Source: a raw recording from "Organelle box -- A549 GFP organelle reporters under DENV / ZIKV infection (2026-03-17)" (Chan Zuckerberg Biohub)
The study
Live A549 human lung adenocarcinoma cells, each well carrying one GFP-tagged organelle marker, were imaged in 3D every 6 hours on a spinning-disk confocal in two uninfected wells, one Dengue-virus well and one Zika-virus well.

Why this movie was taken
It is one of 17 uninfected control fields for the G3BP1 marker (wells A5 and B5; this one is B5), to be compared with 9 Dengue and 9 Zika fields. It was not chosen for what it shows and may be uneventful. Left: GFP-tagged G3BP1, listed as a stress granule marker, as a maximum projection that may not span the whole cell depth; gamma 0.7, fixed contrast, brightest parts can saturate. Right: label-free phase of the same field, one plane, reconstructed from brightfield. No virus was added to this well, and there is no nuclear or membrane marker. Five frames, at 0, 6, 12, 18 and 24 h after the first frame; 0.353 µm per pixel. Cells can move, divide or detach unseen between frames. No correction for bleaching, drift or focus; fields of one well may overlap.

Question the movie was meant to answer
Without virus, how are G3BP1-GFP, its distribution within cells, and the cells' number and shape over 24 h, as a baseline for the infected wells?

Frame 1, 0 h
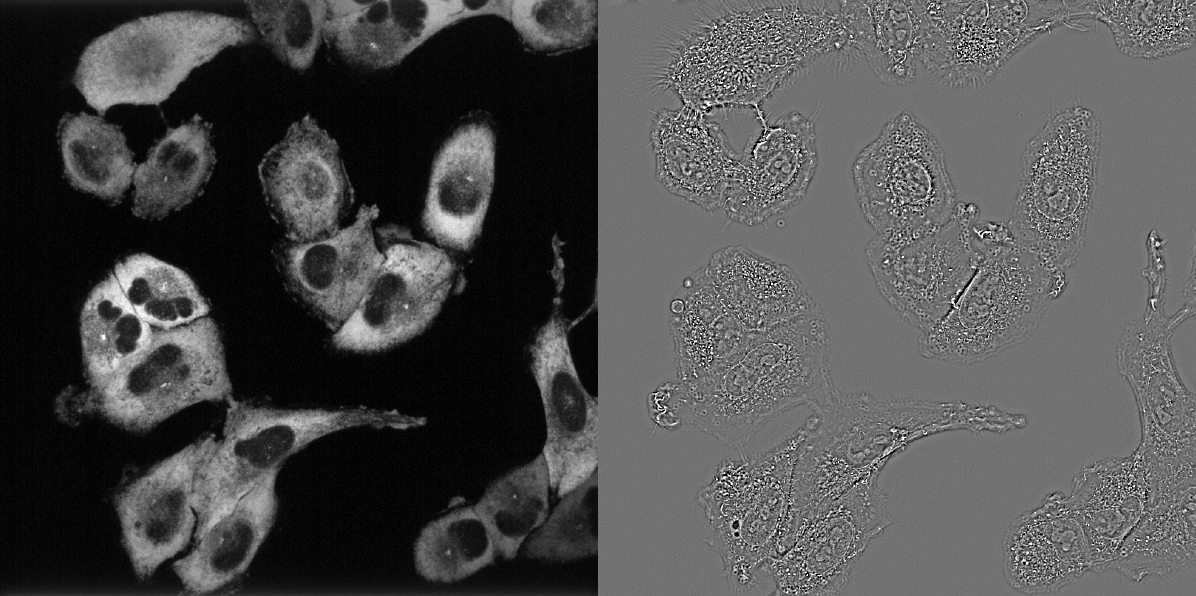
These A549 lung adenocarcinoma cells carry GFP-tagged G3BP1, an RNA-binding protein that normally stays dispersed in the cytosol. In other work, when stress stalls translation and ribosomes run off mRNA, the freed RNA drives G3BP1 to condense into stress granules. Dengue and Zika viruses can suppress or exploit this response, so this uninfected well tests how G3BP1 behaves without them.

At the start the cells look unstressed. G3BP1 fills the cytoplasm as a fine, nearly even haze and is largely excluded from most nuclei, with no cell showing the many scattered foci expected of a stress granule response. Several cells hold one or two small bright spots, often beside the nucleus; these could be a pericentrosomal pool, a small aggregate or a minor granule, and one marker cannot decide. Brightness differs between neighbours, probably through both expression level and cell thickness.

About twenty cells, some cut by the field edge, grow in small islands with open substrate between them. Most are spread, a few extend long processes, and the thick cell with fine peripheral fibres may be partly retracted. Two neighbouring cells in one island have lobed or multiple nuclei, seen as several G3BP1-poor compartments, possibly from earlier faulty divisions.

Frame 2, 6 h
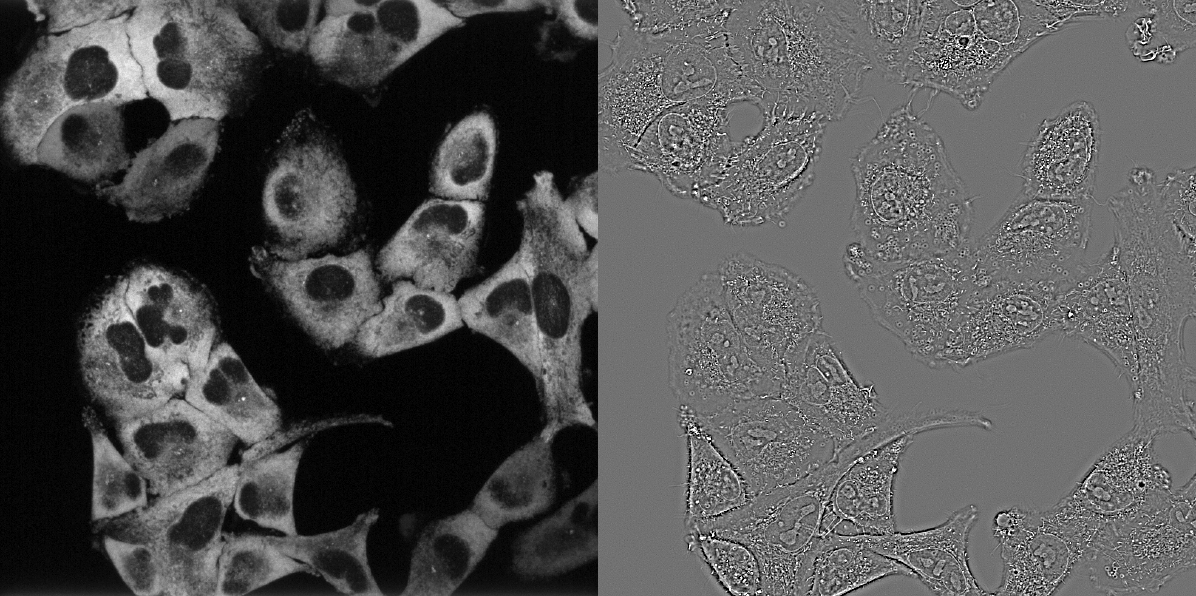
The population is growing and rearranging while G3BP1 stays dispersed. Cell number has risen from about twenty to about thirty. Where the thick, fibre-fringed cell stood, two broad, similarly bright cells now lie side by side, so that cell was probably rounding up to divide rather than simply retracting. The clearest gain is in the lower island, where three cells have become six: small, thick, angular cells now flank the one that keeps its long process. The left and central islands have each gained a cell. Division probably explains much of this, but no mitosis was caught, and cells also entered from the edges.

Migration is rewiring contacts. The elongated cell near the right edge has moved its body along its former thin process, which is now broad and blunt like a leading edge, and the central island now touches its neighbours. Of the two lobed-nucleus cells, one keeps several compartments, but the other now shows a single two-lobed nucleus, so some of its compartments were probably connected lobes rather than separate nuclei.

No cell shows scattered stress granules. Several single spots sit in the hollow of a kidney-shaped nucleus, where the centrosome commonly lies, which favours a pericentrosomal pool over granules without proving it.

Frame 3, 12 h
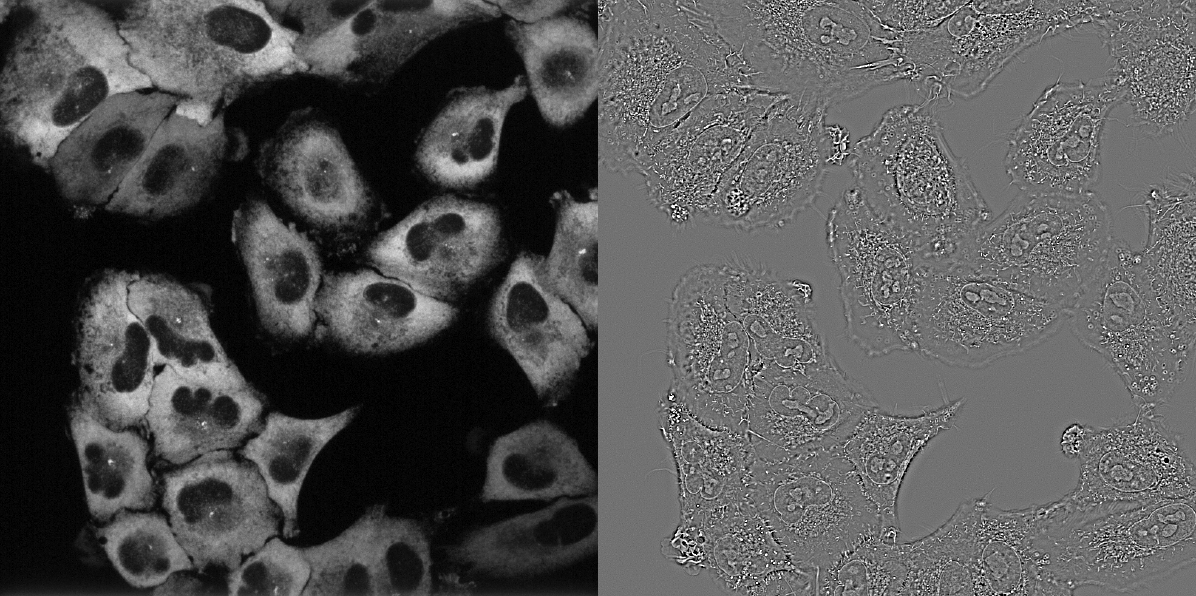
The cells spent this interval remodelling contacts and shape rather than clearly multiplying: the count stays near thirty. The upper-left island has closed the round gap between its cells. In the central island, the top cell has separated from its neighbour and extends a process toward the cell above. The small, thick cells of the lower island have spread and flattened, as daughters do after division. The long-process cell between them has probably withdrawn both ends and become rounder, and the tapered cell beside it is more likely one of those respread small cells.

Nuclear shape also changes without visible division. In the central island, one kidney-shaped nucleus now looks like two joined lobes, but its phase outline is continuous, so this is probably one nucleus with a deeper notch filled by G3BP1-rich cytoplasm. More lower-island nuclei look lobed too. This weakens my suggestion that lobing reflects faulty divisions; interphase deformation, perhaps by cytoskeletal forces, could also produce it.

G3BP1 remains dispersed, still with only one or a few spots near nuclei, so migration triggers no visible stress granule response. In the thick, isolated cell, weaker nuclear exclusion probably reflects cytoplasm overlying the nucleus in projection, not G3BP1 entering it.

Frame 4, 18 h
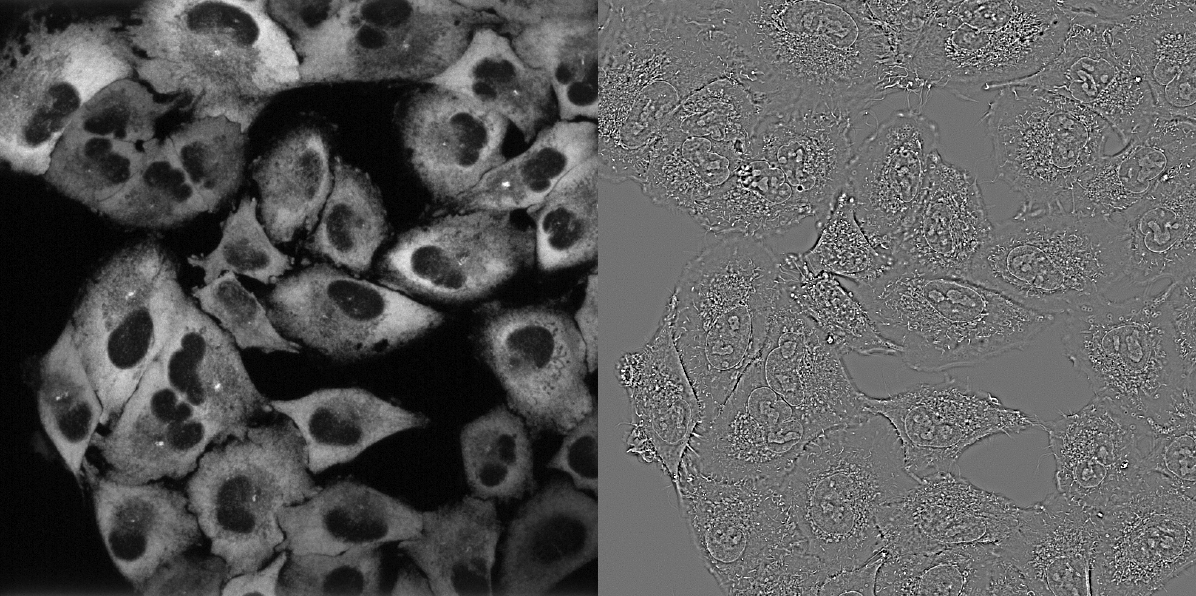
The population has resumed multiplying, rising from near thirty to the high thirties, while G3BP1 remains dispersed. The thick, isolated cell has been replaced by two adjoining cells, and the cell on the left of the central island by two small, angular ones. The two dim cells of the upper-left island have become four similarly dim cells, as expected if daughters split and inherit their mother's cytoplasm and expression level. These are probably divisions, although no mitosis was caught. Cells also arrived or shifted at the right, closing open substrate.

The central-island nucleus with two joined lobes is more compact again, though still notched. In the left island, one of the two cells lobed at the start now has a smooth oval nucleus, with no sign of division there. Both favour reversible deformation over faulty division. By contrast, the cell at the top edge still holds one large and one small compartment, as it did at the start, so true multinucleation is plausible there.

A cell with a very bright perinuclear spot now lies to the right of the central island. Two cells held bright spots nearby at 12 h, the separated top cell and one at the right edge. Nuclear shape fits the first and spot brightness the second, so whether the spot persisted is unresolved. No cell shows scattered granules, so proliferation and crowding trigger no visible response at these sampled times.

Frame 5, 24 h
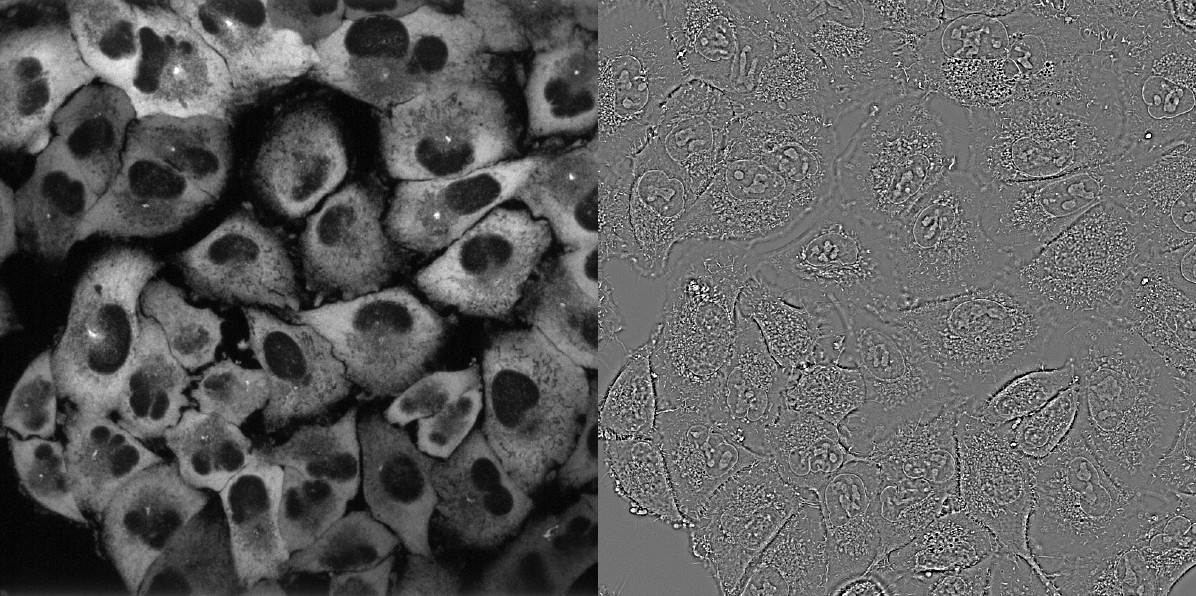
The population keeps dividing and packs into a nearly continuous sheet, from the high thirties to about fifty cells, counting those cut by the edge. Cell number has more than doubled in 24 h, although cells entering from the edges contribute. Near the right edge, two small, thick, closely apposed cells are probably recent daughters. Their weakly excluded nuclei probably reflect overlying cytoplasm, though G3BP1 mixed in at mitosis could add to this. A strongly rounded cell at the lower edge could be entering mitosis, but it is cut off.

In the left island, the two formerly lobed cells differ. One is still a single large cell, its nucleus smooth but curved around a bright, elongated spot. Smaller cells, two of them thick like recent daughters, now crowd the other's place, so it or a neighbour may have divided; whether lobing blocks division stays open. The large-and-small nuclear pair at the top persists. The two small, angular cells of the central island appear to have respread, as daughters do.

In broad, flat cells, G3BP1-poor threads, probably mitochondria excluding cytosol, stand out. The bright spot right of the central island is again beside its cell's nucleus, which favours a structure stable over this interval. With no scattered granules at any of the five time points, the baseline is proliferating, motile cells with dispersed G3BP1 and occasional single perinuclear spots, which should not be counted as infection-induced granules.

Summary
G3BP1 is an RNA-binding protein that stays dispersed in the cytosol while translation runs; in other work, stress that releases mRNA from ribosomes makes it condense into granules. Here the dispersed state held at all five time points while the cells migrated and multiplied.

At 0 h about twenty cells formed small islands with open substrate between them. By 6 h there were about thirty: the lower island doubled, and two broad cells stood where one thick cell had been, probably its daughters. From 6 to 12 h they mainly remodelled contacts and shape: small thick cells spread, the upper-left island closed its gap and a long process disappeared. By 18 h the count reached the high thirties, with small paired cells and four dim cells in place of two. By 24 h it reached about fifty, counting edge cells, and the islands had merged into a nearly continuous sheet. Division probably drove most of this increase, but no definite mitosis was caught and cells also entered from the edges.

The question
Uninfected cells keep G3BP1-GFP dispersed in the cytoplasm and largely out of the nucleus, with no scattered stress granules in any frame. Many carry one or a few perinuclear spots at every time point, so the baseline is not zero spots. The brightest foci stayed at roughly 40 to 50 per field while cells more than doubled; the same count rose from 35 to 488 in one Zika field and from 61 to 175 in one Dengue field, where scattered foci are obvious. Brightness varies between neighbours, and the median over cell-covered area falls about 12% by 18 h, which bleaching, dim newcomers or thinner cells could explain. Shapes change from spread or elongated to more closely packed.

The movie answers the question clearly for distribution and shape, but only partly for expression level and proliferation. Six-hour gaps could hide brief granules, and this is one field.

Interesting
1. Nuclear lobing is common and can reverse: one central-island nucleus looked bilobed at 12 h and was more compact, though notched, at 18 h, and a left-island nucleus went from lobed to smooth without visible division. Cytoskeletal forces may deform them, as cytoskeletal perturbation alters nuclear lobing in HL-60 cells [PMC516025]. One top-edge cell instead kept a large and a small nuclear compartment for 24 h, suggesting true multinucleation. Confidence is moderate, because cell identity is inferred across gaps. Imaging a DNA and lamin marker every few minutes, with and without myosin or microtubule inhibitors, would test this.

2. A bright perinuclear spot probably persisted in one cell from 18 to 24 h; its origin at 12 h is ambiguous, because two nearby cells held bright spots. It could be a centrosome-associated pool or a stable aggregate; identity is unknown. Pericentrin and TIA-1 or PABP staining would separate centrosome from granule, while cycloheximide should dissolve a conventional stress granule [PMC4117795].

3. The upper-left dim pair became four similarly dim cells by 18 h, suggesting that daughters inherit reporter level. Confidence is moderate; shared thickness or neighbours moving in could mimic this. Lineage tracking with a volume marker would test it. If true, sister cells are not independent samples, and reporter level needs controlling because G3BP1 overexpression can itself induce granules [PMC13036192].

